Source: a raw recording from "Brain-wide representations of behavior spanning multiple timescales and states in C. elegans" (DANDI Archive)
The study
The authors record calcium in many head neurons of freely crawling adult C. elegans while measuring locomotion and feeding, and ask how neurons across the brain represent behaviour, over which timescales, and how this depends on the animal's state. The collection holds 38 worms; some received one brief heat pulse halfway through.

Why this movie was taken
It is one recording of many, not chosen for what it shows. A young adult (NeuroPAL strain SWF702) is followed by a tracking stage under a spinning-disk confocal. Spots are neuronal nuclei, not identified here. Left: GCaMP (brighter with higher calcium) as recorded, turning with the head. Top right: GCaMP, centred and rotated to hold the head roughly still; the nose may face either side. Bottom right: calcium-insensitive red nuclear markers, aligned alike; changes shared with this panel are motion or focus. Fast movement smears nuclei. Each frame is a maximum projection over depth, so overlapping nuclei merge; one volume every 0.6 s, 100 frames, 0 to 59.55 s, from a recording of about 16 min. Pixels 0.36 µm; contrast fixed; bleaching not corrected. An infrared laser warms the worm by about 10 °C for 1 s at about 16 s (gone within 3 s).

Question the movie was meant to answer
Do neuronal calcium signals and the worm's movement change over time, including around the heat pulse, and in which spots?

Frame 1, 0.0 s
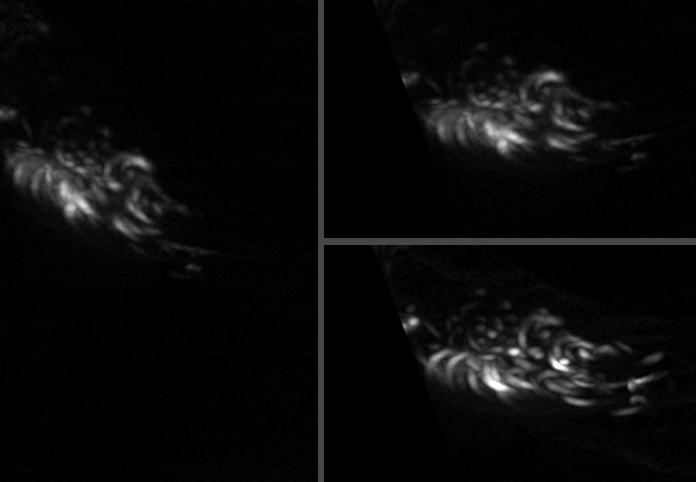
The worm's head holds most of its brain: ganglia packed around the nerve ring, a loop of neuropil encircling the pharynx. Sensory neurons there feed interneurons and the command and head motor neurons that set forward crawling, reversals, turns and head bending. Most C. elegans neurons signal with graded potentials, and calcium entering through voltage-gated channels tracks their depolarisation; GCaMP in the nuclei reports this with a lag of a second or so. A brief infrared pulse at about 16 s will test how this network responds to sudden warming by about 10 °C; in other work heat at the head is sensed largely by AFD and FLP, with AFD contributing to avoidance above about 35 °C (PMC3308950).

At this moment the animal is unstimulated and, by the recording's own behaviour record, crawling backward at about 0.14 mm/s. Its head is moving quickly, since nuclei in both GCaMP and the red reference are drawn into matching arcs while the volume is scanned. The nose probably lies at the tapering end, where nuclei thin out. GCaMP is strongest in a crowded cluster on one side of the head and in a curved patch opposite, whereas several anterior nuclei are clear in red but faint in GCaMP. Those cells may have low calcium or simply express less sensor; one frame cannot separate these, and the bright cluster contains overlapping nuclei.

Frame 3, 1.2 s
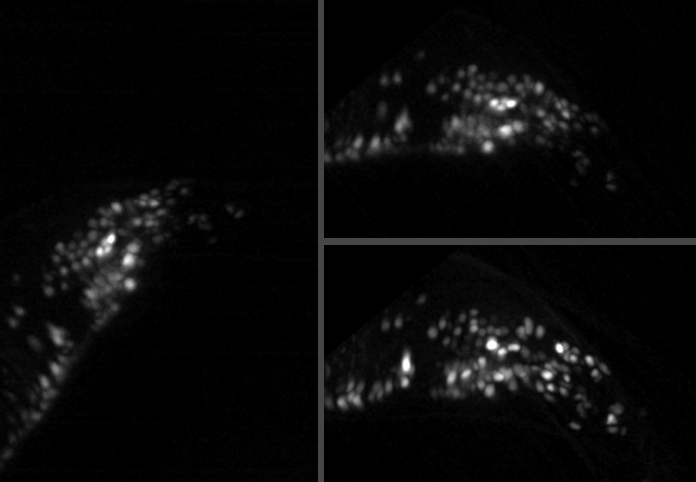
The worm is swinging its head and neck through a large reorientation while backing up, then nearly holding its head still. The neck axis turns by very roughly a right angle in 1.2 s, and nuclei drawn into arcs at the start become compact, in GCaMP and the red reference alike. The animal ends with its nose curled toward the side carrying a row of nuclei that runs back along the body. These are probably the retrovesicular ganglion and ventral cord motor neurons, which would make this a ventral bend and supports the earlier guess about the nose. Head motor neurons contracting ventral muscle while dorsal muscle relaxes would produce it. The stage follows the worm, so travel is not visible here, but the behaviour record scores a reversal, so the bend probably arrived from the body behind rather than starting at the nose.

GCaMP stays strong in a tight group mid-ganglion and a few ventral nuclei. Red does not share this ranking, so calcium or sensor level differs between cells. Smearing hides their earlier levels, so no rise can be claimed; these are pre-heat values.

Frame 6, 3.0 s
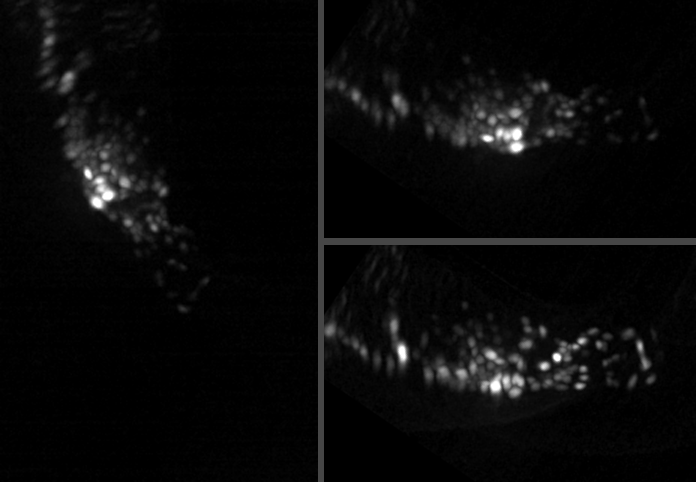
The worm's neck straightens out of the ventral bend and curves slightly the other way by 1.8 s, then the whole head sweeps about 120° toward the ventral side by 3.0 s. The neck itself stays fairly straight or slightly dorsally curved, with the presumed ventral cord on its outer side, so the sweep is driven by body bending farther back. The behaviour record scores continuous backward crawling here, which fits: in a reversal the body bends first and the head is swung by it. That needs a handover between opposing body motor neurons, but the full posture is out of view.

GCaMP becomes most intense in a few nuclei at the ventral edge of the ganglion, still strong after the smearing at 2.4 s eases. Their red neighbourhood does not brighten as much, so a calcium rise is plausible. However, the earlier mid-ganglion bright group now lies close to them in projection, so a roll of the head or overlap could contribute. This is spontaneous behaviour, well before the heat.

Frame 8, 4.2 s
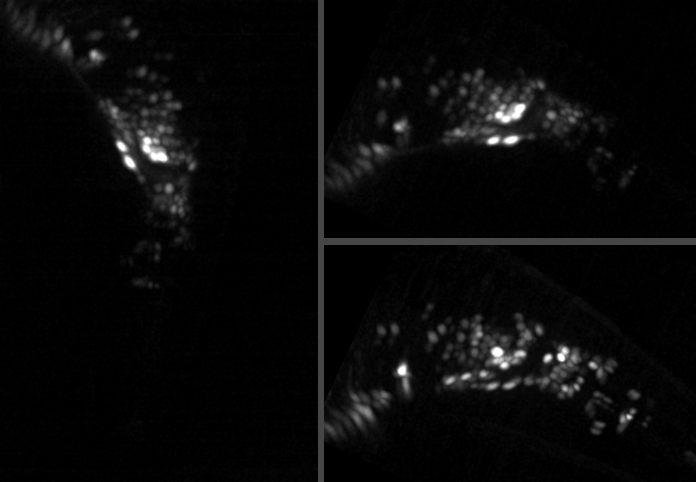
The worm is bending its neck ventrally again, replacing the slight dorsal curve at 3.0 s. The neck is nearly straight at 3.6 s, and by 4.2 s the presumed ventral side is concave, with both nose and trailing ventral row angled toward it. Ventral muscle activation with dorsal relaxation would produce this; since the behaviour record has the worm still backing up, it is one more phase of a backward undulation, not a turn.

The bend opens a gap between two groups of high-GCaMP nuclei: a pair on the ventral edge and a cluster deeper in the ganglion, just behind the nucleus-poor band that is probably the nerve ring. The red nuclei shift similarly, so overlap contributed to the earlier ventral-edge intensity. Even separated, the pair and cluster are at the top of the displayed range, and GCaMP relative to red in this region is higher than at 1.2 s, so a calcium rise during the reversal remains likely. The ventral pair, only modest in red, stays strong in GCaMP as the curvature reverses, so its signal does not simply follow bend direction, allowing for sensor lag. In other work AVA and its partners are active during backward movement (PMC8439659), but these nuclei cannot be assigned.

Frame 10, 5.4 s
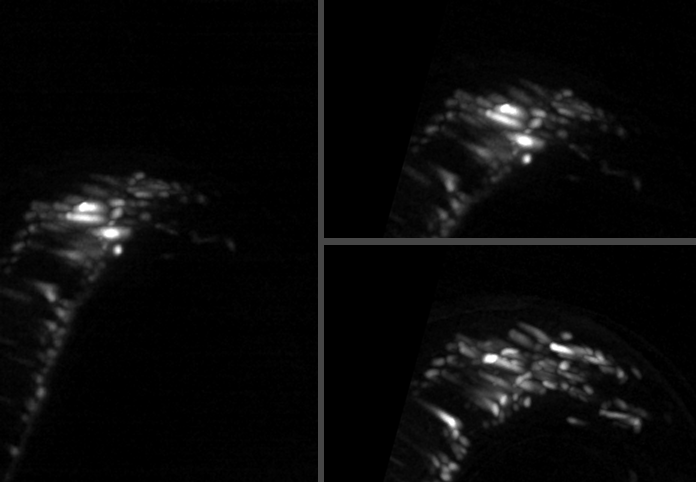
The worm deepens its ventral bend sharply: within 1.2 s the neck and the body behind it fold from a shallow curve to nearly a right angle, with a long row of probable ventral cord nuclei on the concave side. Strong ventral muscle contraction with dorsal relaxation would hold this shape. The nose itself, however, swings dorsally by about 80°, while the trailing neck rotates the same way even further. A nose-led ventral turn would not look like this. The head takes on roughly the direction that more posterior segments had a moment earlier, as expected of an animal backing along a curved track, and the behaviour record indeed scores a reversal here at roughly 0.12 mm/s.

The ventral pair and deeper cluster keep strong GCaMP through the fold at 4.8 s. By 5.4 s motion streaks GCaMP and red nuclei alike, and the pair seems unequal, but no calcium change can be claimed. The heat pulse is still more than 10 s away.

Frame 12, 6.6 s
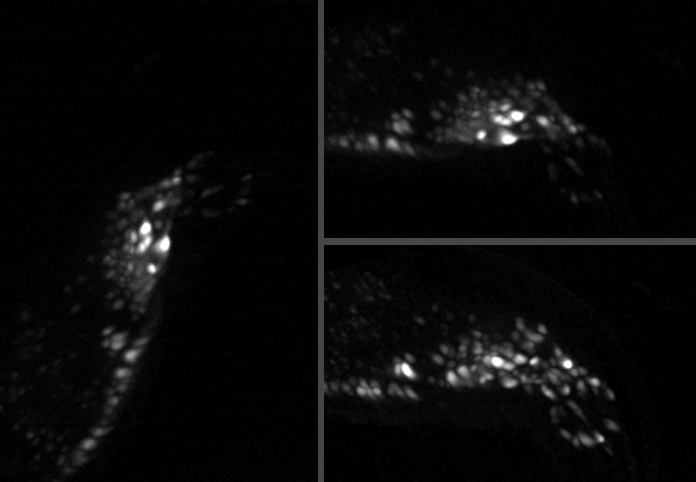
The worm is passing its ventral bend forward along the body as it crawls backward. At 5.4 s the neck and ganglion were folded; by 6.0 s the presumed ventral cord behind them has straightened, and by 6.6 s it curves slightly dorsally while the nose is bent ventrally at roughly a right angle. This order matches the reversal scored in the behaviour record. In other work, backward crawling is driven by A-class motor neurons acting as local oscillators under AVA control (PMC5780044), so the bend is probably handed from segment to segment toward the head.

As motion slows, the ventral pair and deeper cluster reappear as compact nuclei with GCaMP still strong, so their activity or high sensor level outlasts the bend's passage. The pair's two nuclei, touching at 6.0 s, separate by 6.6 s, probably through straightening of the ventral side or a roll. The anterior one looks larger and more intense in GCaMP while red there stays modest; a calcium rise is possible, but merging with a neighbour could also explain it.

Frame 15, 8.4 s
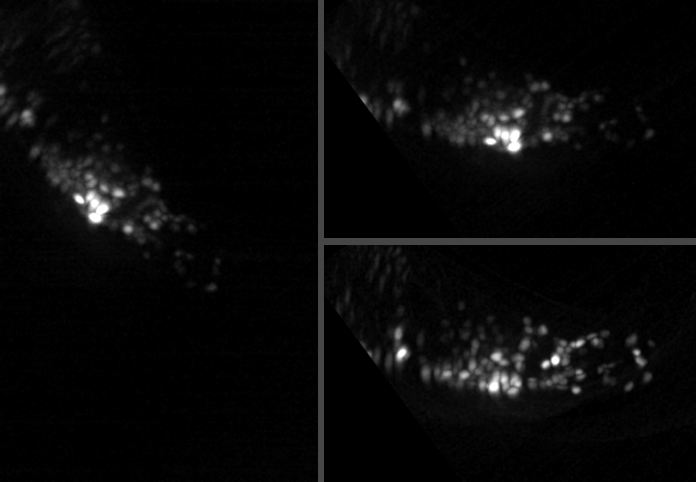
The worm keeps backing: it straightens out of its ventral nose bend and, by 8.4 s, swings its whole head well over 90° toward the ventral side, while the neck curves gently the opposite way. The dorsal curve seen behind the ganglion at 6.6 s deepens at 7.2 s while the nose is still tipped ventrally, and the nose then lifts dorsally by 7.8 s. A bend travelling from body to head fits the reversal scored here. Streaks along the ventral cord at 7.2 s suggest sliding along the body axis, but stage motion could contribute. Much the same sequence occurred around 1.2–3.0 s, so the backward undulation repeats about every 5.4 s, probably set by alternating dorsal and ventral body motor neurons.

The nuclei with strong GCaMP now crowd into a ventral-edge group, with members of the deeper cluster projecting between or beside the ventral pair. Red nuclei crowd there too, so head roll or bending explains much of it. Yet compared with the same posture one undulation earlier, the brightest GCaMP nuclei are roughly a fifth stronger while red is unchanged, so calcium in this group has probably climbed during the reversal. The group sits at the top of the displayed range, which would hide further rises.

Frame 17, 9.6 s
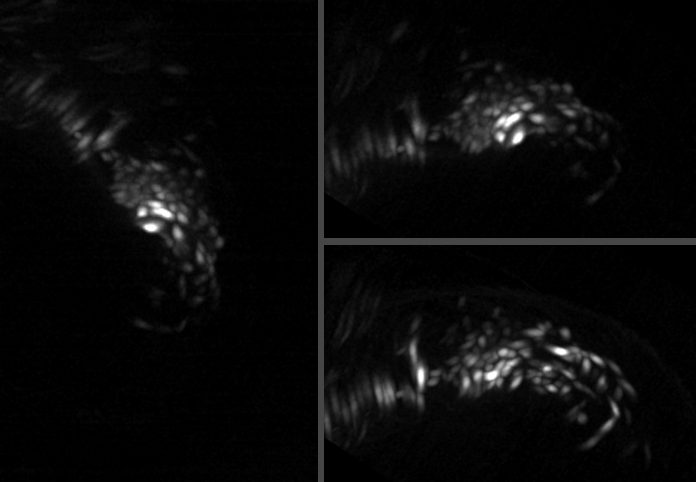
The worm reaches the end of its long reversal, which the behaviour record closes at 9.6 s, and begins another ventral bend: its neck, slightly dorsally curved at 8.4 s, is nearly straight at 9.0 s and arches ventrally by 9.6 s with the nose curled under. The same order ran at 3.0–4.2 s, but there the body led. Now the nose bends most while the body just behind the ganglion stays fairly straight, though it is smeared across its axis and so is itself swinging sideways. A head-led ventral bend at the end of backing suits the switch from reversal to turn; in other work, turning-associated neurons such as RIV become active in turns, which do not occur during sustained backward crawling (PMC10617738).

At 9.0 s the ventral pair and deeper cluster separate cleanly, so overlap caused much of the crowding at 8.4 s. The bend then packs them together again. Both are at the top of the displayed range at 9.0 s and remain strong in GCaMP at 9.6 s, so their activity holds to the end of the reversal, while nuclei at the dorsal edge beside the nerve ring stay faint. The heat pulse has not yet come.

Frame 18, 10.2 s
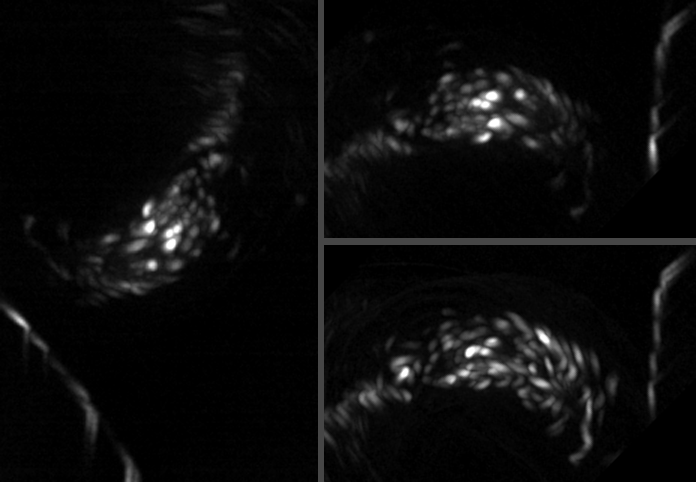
The worm spreads its ventral bend backward from the nose: at 9.6 s mainly the nose was curled, but by 10.2 s the ganglion and the body just behind it arch ventrally too, while the head sweeps about 80° to the ventral side. Ventral muscle contraction recruited from head to neck would do this, and the backing scored until 9.6 s has ended, so this is a head-led turn following a reversal. The fold at 4.8 s looked similar but ran the other way, from body to head.

A long streak with short spurs, new in GCaMP and red alike, appears just beyond the nose. It is probably the worm's own mid-body or tail swinging past, suggesting a tightly curved, perhaps omega-like posture, though its identity is unproven.

As smearing eases, the ventral pair and the deeper cluster separate again, both with strong GCaMP. One more dorsal nucleus stands out in GCaMP but not in red; calcium may have risen there, but the bend also displaces the cluster dorsally, and sharper imaging could explain it.

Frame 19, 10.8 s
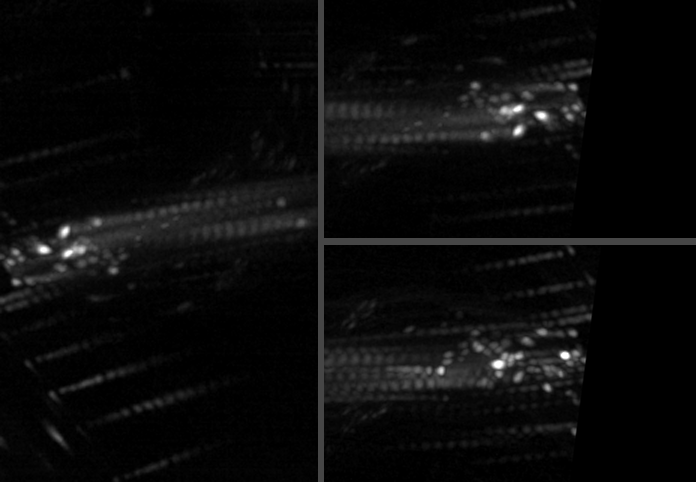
The worm, or more likely the stage beneath it, jumps so far within this one volume that the animal's own behaviour can hardly be read. Nuclei become evenly spaced beads, one per depth plane, and those well outside the head trail in the same direction as those in the neck. Muscle-driven undulation would move separate body segments along different paths, so a tracking correction fits better than a lunge. The head ends at the field's edge with its nose cut off, so the beaded neck is no evidence of posture.

Beyond the head, the former long streak now resolves into a row of separate trails, which supports it being the worm's own body, perhaps ventral cord neurons.

The ventral pair and deeper cluster were scanned while nearly still and keep strong GCaMP. The pair's members lie farther apart, perhaps because the ventral bend is relaxing, though motion between planes could do this. The dorsal nucleus that stood out at 10.2 s cannot be followed confidently.

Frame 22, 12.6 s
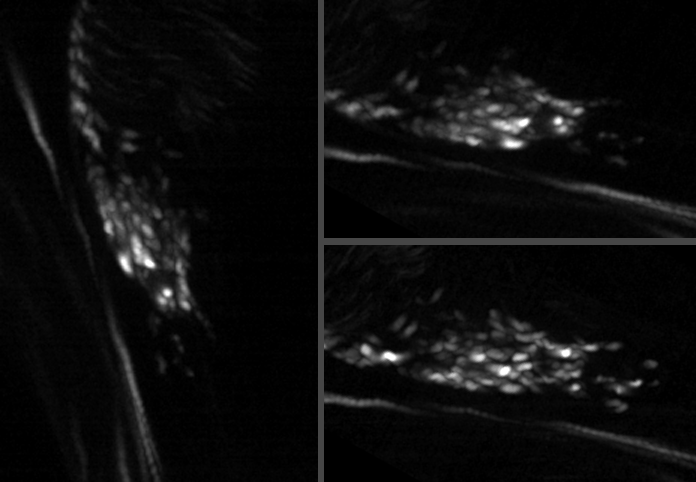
The worm is moving out of its ventral bend while its head travels alongside its own body, as in a tight, omega-like turn. By 12.0 s the ventral concavity lies behind the ganglion and the nose is tipped dorsally; by 12.6 s the neck is nearly straight, after a dorsal rotation of roughly 75°. A bend passing from head to body fits dorsal muscle relieving ventral muscle as the animal leaves the turn. The behaviour record scores a brief reversal from 11.4 to 12.6 s, but it follows directly on the tracking jump, so forward or backward sliding is uncertain here.

The row beside the head was discrete nuclei at 12.0 s, then long lines along its ventral flank, which strengthens its reading as the worm's own nerve cord. It streaks far more than the head nuclei, so the body is probably sliding past the head. A tight ventral turn after some 10 s of backing is the usual C. elegans way to change heading.

The head's shift from one field edge to the other by 11.4 s, then its recentring, supports the tracking explanation. The anterior member of the ventral pair and the deeper cluster keep strong GCaMP. A compact nucleus farther forward stands out in GCaMP more than red, but a single smeared volume establishes no rise. This is still pre-heat.

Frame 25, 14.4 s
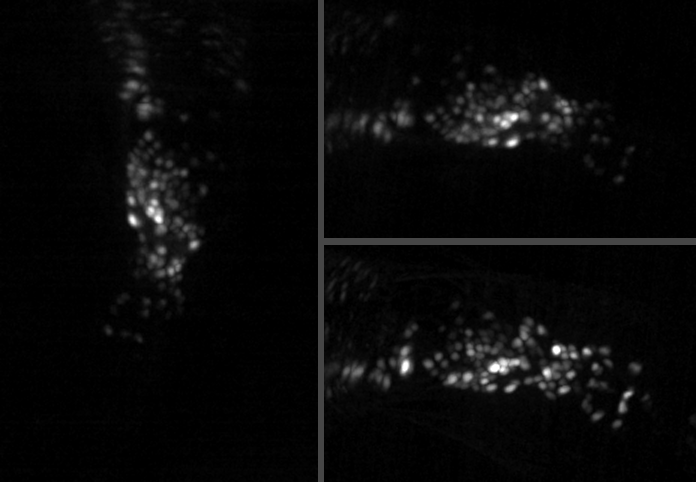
The worm comes out of its tight turn and its brain begins to change pattern: the neurons that were strongest during the reversal fade as a dorsal one lights up. The body row, still flanking the head at 12.6 s, is just a trace behind the neck at 13.2 s and then gone, so head and body have separated, as they would on leaving an omega-like posture. The head first swings dorsally by roughly 45°, then turns back ventrally by about 65° as the nose curls under by 14.4 s, while the neck stays nearly straight. A nose-led bend suits forward crawling, and the behaviour record gives forward movement of about 0.06 mm/s.

The ventral pair is clearly resolved again, led by its anterior member. With the deeper cluster it is still among the strongest in GCaMP, but GCaMP relative to red in this region drops by about an eighth between 13.2 and 14.4 s, and fewer nuclei reach the top of the displayed range. Over the same three volumes one dorsal nucleus, at the edge beside the nerve ring, climbs by about 60% in GCaMP against some 10% in red. A steady climb is unlikely to be overlap alone, so its calcium is probably rising as the worm goes forward. This is spontaneous and still pre-heat.

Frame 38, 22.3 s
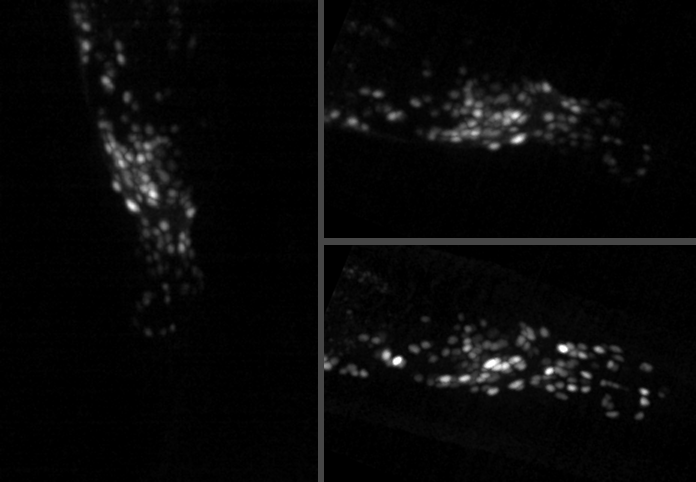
The worm switches from forward crawling to a reversal within about a second of the heat pulse, and its neurons switch with it. Before the pulse the dorsal nucleus beside the nerve ring keeps climbing in GCaMP, to more than twice its 13.2 s level by 16.2 s with little red change, while the ventral pair and deeper cluster weaken. At 16.8 s nuclei streak along a dorsally curved body, so the animal is sliding quickly along its axis, and the behaviour record scores backing from 16.9 to 20.5 s. The head swings ventrally by 18.0 s and back by 20.5 s, then turns only about 20–30° by 22.3 s. In other work AFD and FLP mediate avoidance of heat at the head (PMC3308950), so a heat-evoked reversal is likely, though this worm also reverses unprompted.

GCaMP relative to red falls across the whole head by nearly half at 16.8 s and recovers by about 18 s; warming of the sensor explains this better than brain-wide inhibition, with smearing lowering both signals. Beyond that dip, the dorsal nucleus stays at about a third of its pre-pulse level through the reversal, whereas the ventral pair and deeper cluster strengthen to 20 s, the pair past its 15.6 s level. By 22.3 s, with backing over, the dorsal nucleus is rising again and the ventral group fading.

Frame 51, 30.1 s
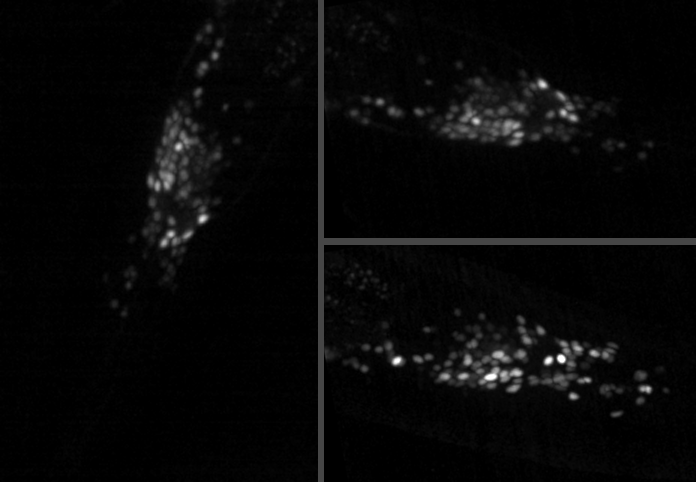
The worm runs forward and then slows to a near standstill, while its neurons complete the shift away from the reversal pattern. The nose curls ventrally by 24.7 s, the neck swings about 35° the same way by 26.5 s, and the head then stays nearly still to 30.1 s. The behaviour record gives about 0.10 mm/s forward at 21–24 s, 0.04 by 24–27 s and close to zero afterwards, so this is a gentle ventral steer during forward movement followed by a pause.

The dorsal nucleus beside the nerve ring almost doubles in GCaMP between 22.3 and 24.7 s and stays high for over 5 s, while red there rises by about a third, so sustained calcium elevation is likely. A mid-ganglion nucleus and several anterior dorsal ones also gain prominence. The ventral pair and deeper cluster fade, with GCaMP relative to red in their region down by about a fifth.

In other work, neurons of the forward group, such as RME, and of the backward group, such as AVA, are active in opposition (PMC13661047). The change began as backing ended, so it probably follows the motor switch more than the warming itself, which was already gone. Slight head roll, seen as red nuclei shifting, could contribute.

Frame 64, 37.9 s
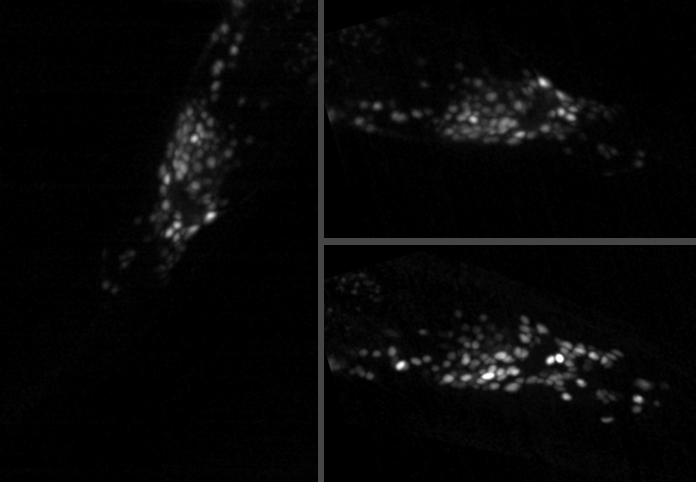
The worm remains nearly stationary, with the behaviour record at about 0.01 mm/s, and the neuronal pattern that followed its reversal is largely maintained. Its head makes small shifts at about 32.5 and 34.3 s, when nuclei elongate along the body axis, and otherwise holds its ventrally bent posture. Low, steady muscle tone probably holds it.

The dorsal nucleus beside the nerve ring stays among the strongest throughout, so its elevated GCaMP has now persisted for more than 13 s. It dims near 33.1–33.7 s, but red there dims too, so movement or roll accounts for much of that dip. The mid-ganglion nucleus also stays prominent. Such persistence, through a run and then a pause, suits a sustained non-reversing state better than a brief heat response. Ventral nuclei just behind the ring fade only slightly further relative to red, so any additional calcium fall is small and bleaching may share in it. More nuclei in the dorsal part of the ganglion become distinct, but red nuclei near the ring converge and partly separate again, so roll or focus could explain that.

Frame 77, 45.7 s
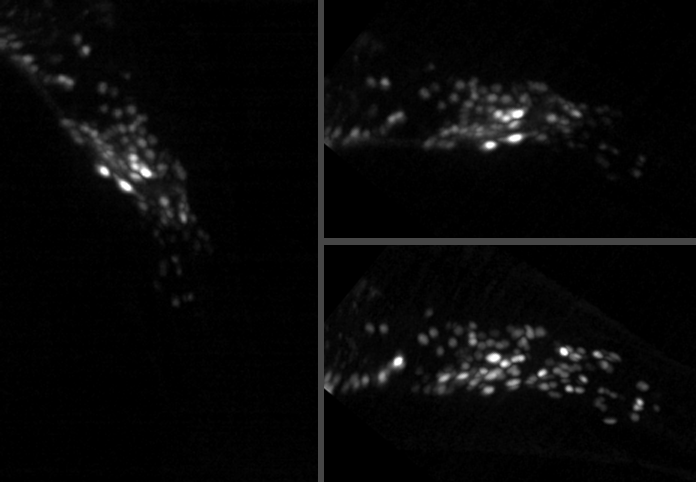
The worm leaves its pause and starts to back up, and its neurons swap activity together with the change in direction. The behaviour record scores a reversal from 40.9 s, reaching about 0.11 mm/s. Up to 40.3 s posture and the strong dorsal nucleus beside the nerve ring persist. That nucleus then loses more than half its GCaMP by 42.1 s, starting as the reversal starts, while the ventral pair and deeper cluster rise about a second later; by 43.3 s they are intense and stay so to 45.7 s, reaching the top of the displayed range. Red at the dorsal nucleus falls too, but far less, and red in the ventral region hardly changes, so calcium probably fell in one population and rose in the other, although rearranged red nuclei indicate some head roll.

The neck meanwhile swings dorsally by roughly 60° or more while the nose remains ventrally flexed, as when a bend reaches the head from behind during backing. In other work AVA is active during backward movement (PMC8439659); these cells cannot be identified, but their timing is what a reversal population would show. No new heat pulse was given, so the swap is spontaneous.

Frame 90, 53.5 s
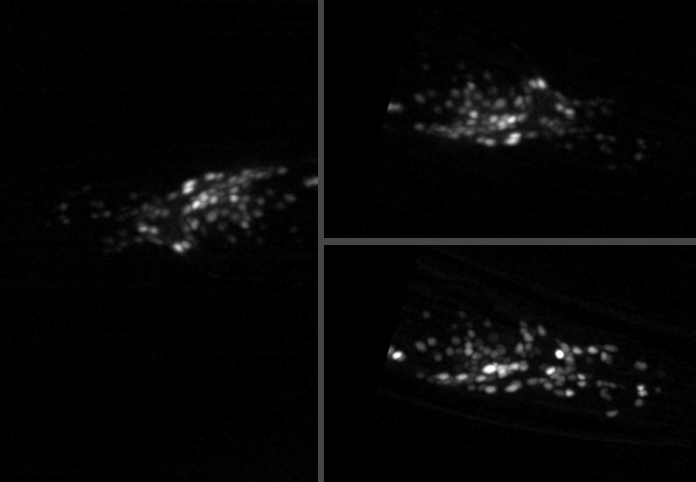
The worm ends its reversal with a ventral turn and runs forward, and its neurons switch back to the pattern of its earlier non-reversing stretch. The behaviour record ends the backing at 48.1 s and gives about 0.1 mm/s forward from 48 to 54 s. The neck straightens by 46.9 s and the head drifts ventrally by 48.1 s. The nose curls ventrally by 49.3 s and the whole head follows by nearly a right angle by 51.7 s; its direction is then steady, as on a straight run, with the animal itself still travelling.

The ventral pair and deeper cluster peak near 47 s and stay strong into the turn. The nucleus at the dorsal edge beside the nerve ring starts to brighten around 49–50 s and is prominent by 51.1 s while the pair is still strong; the ventral nuclei then dim by 52.3–53.5 s. Red follows neither change closely, so calcium probably rose dorsally before it had fallen far ventrally, although the pair's nuclei have shifted together, indicating some roll, and the display ceiling hides the first part of the ventral decline.

A ventral reorientation also accompanied the forward run near 24–26 s. In other work, turns occur as worms pass from backward to forward crawling and involve RIV, SMB and SAA (PMC10617738), which fits this order. The recurrence over 30 s after the heat suggests internally generated state switching.

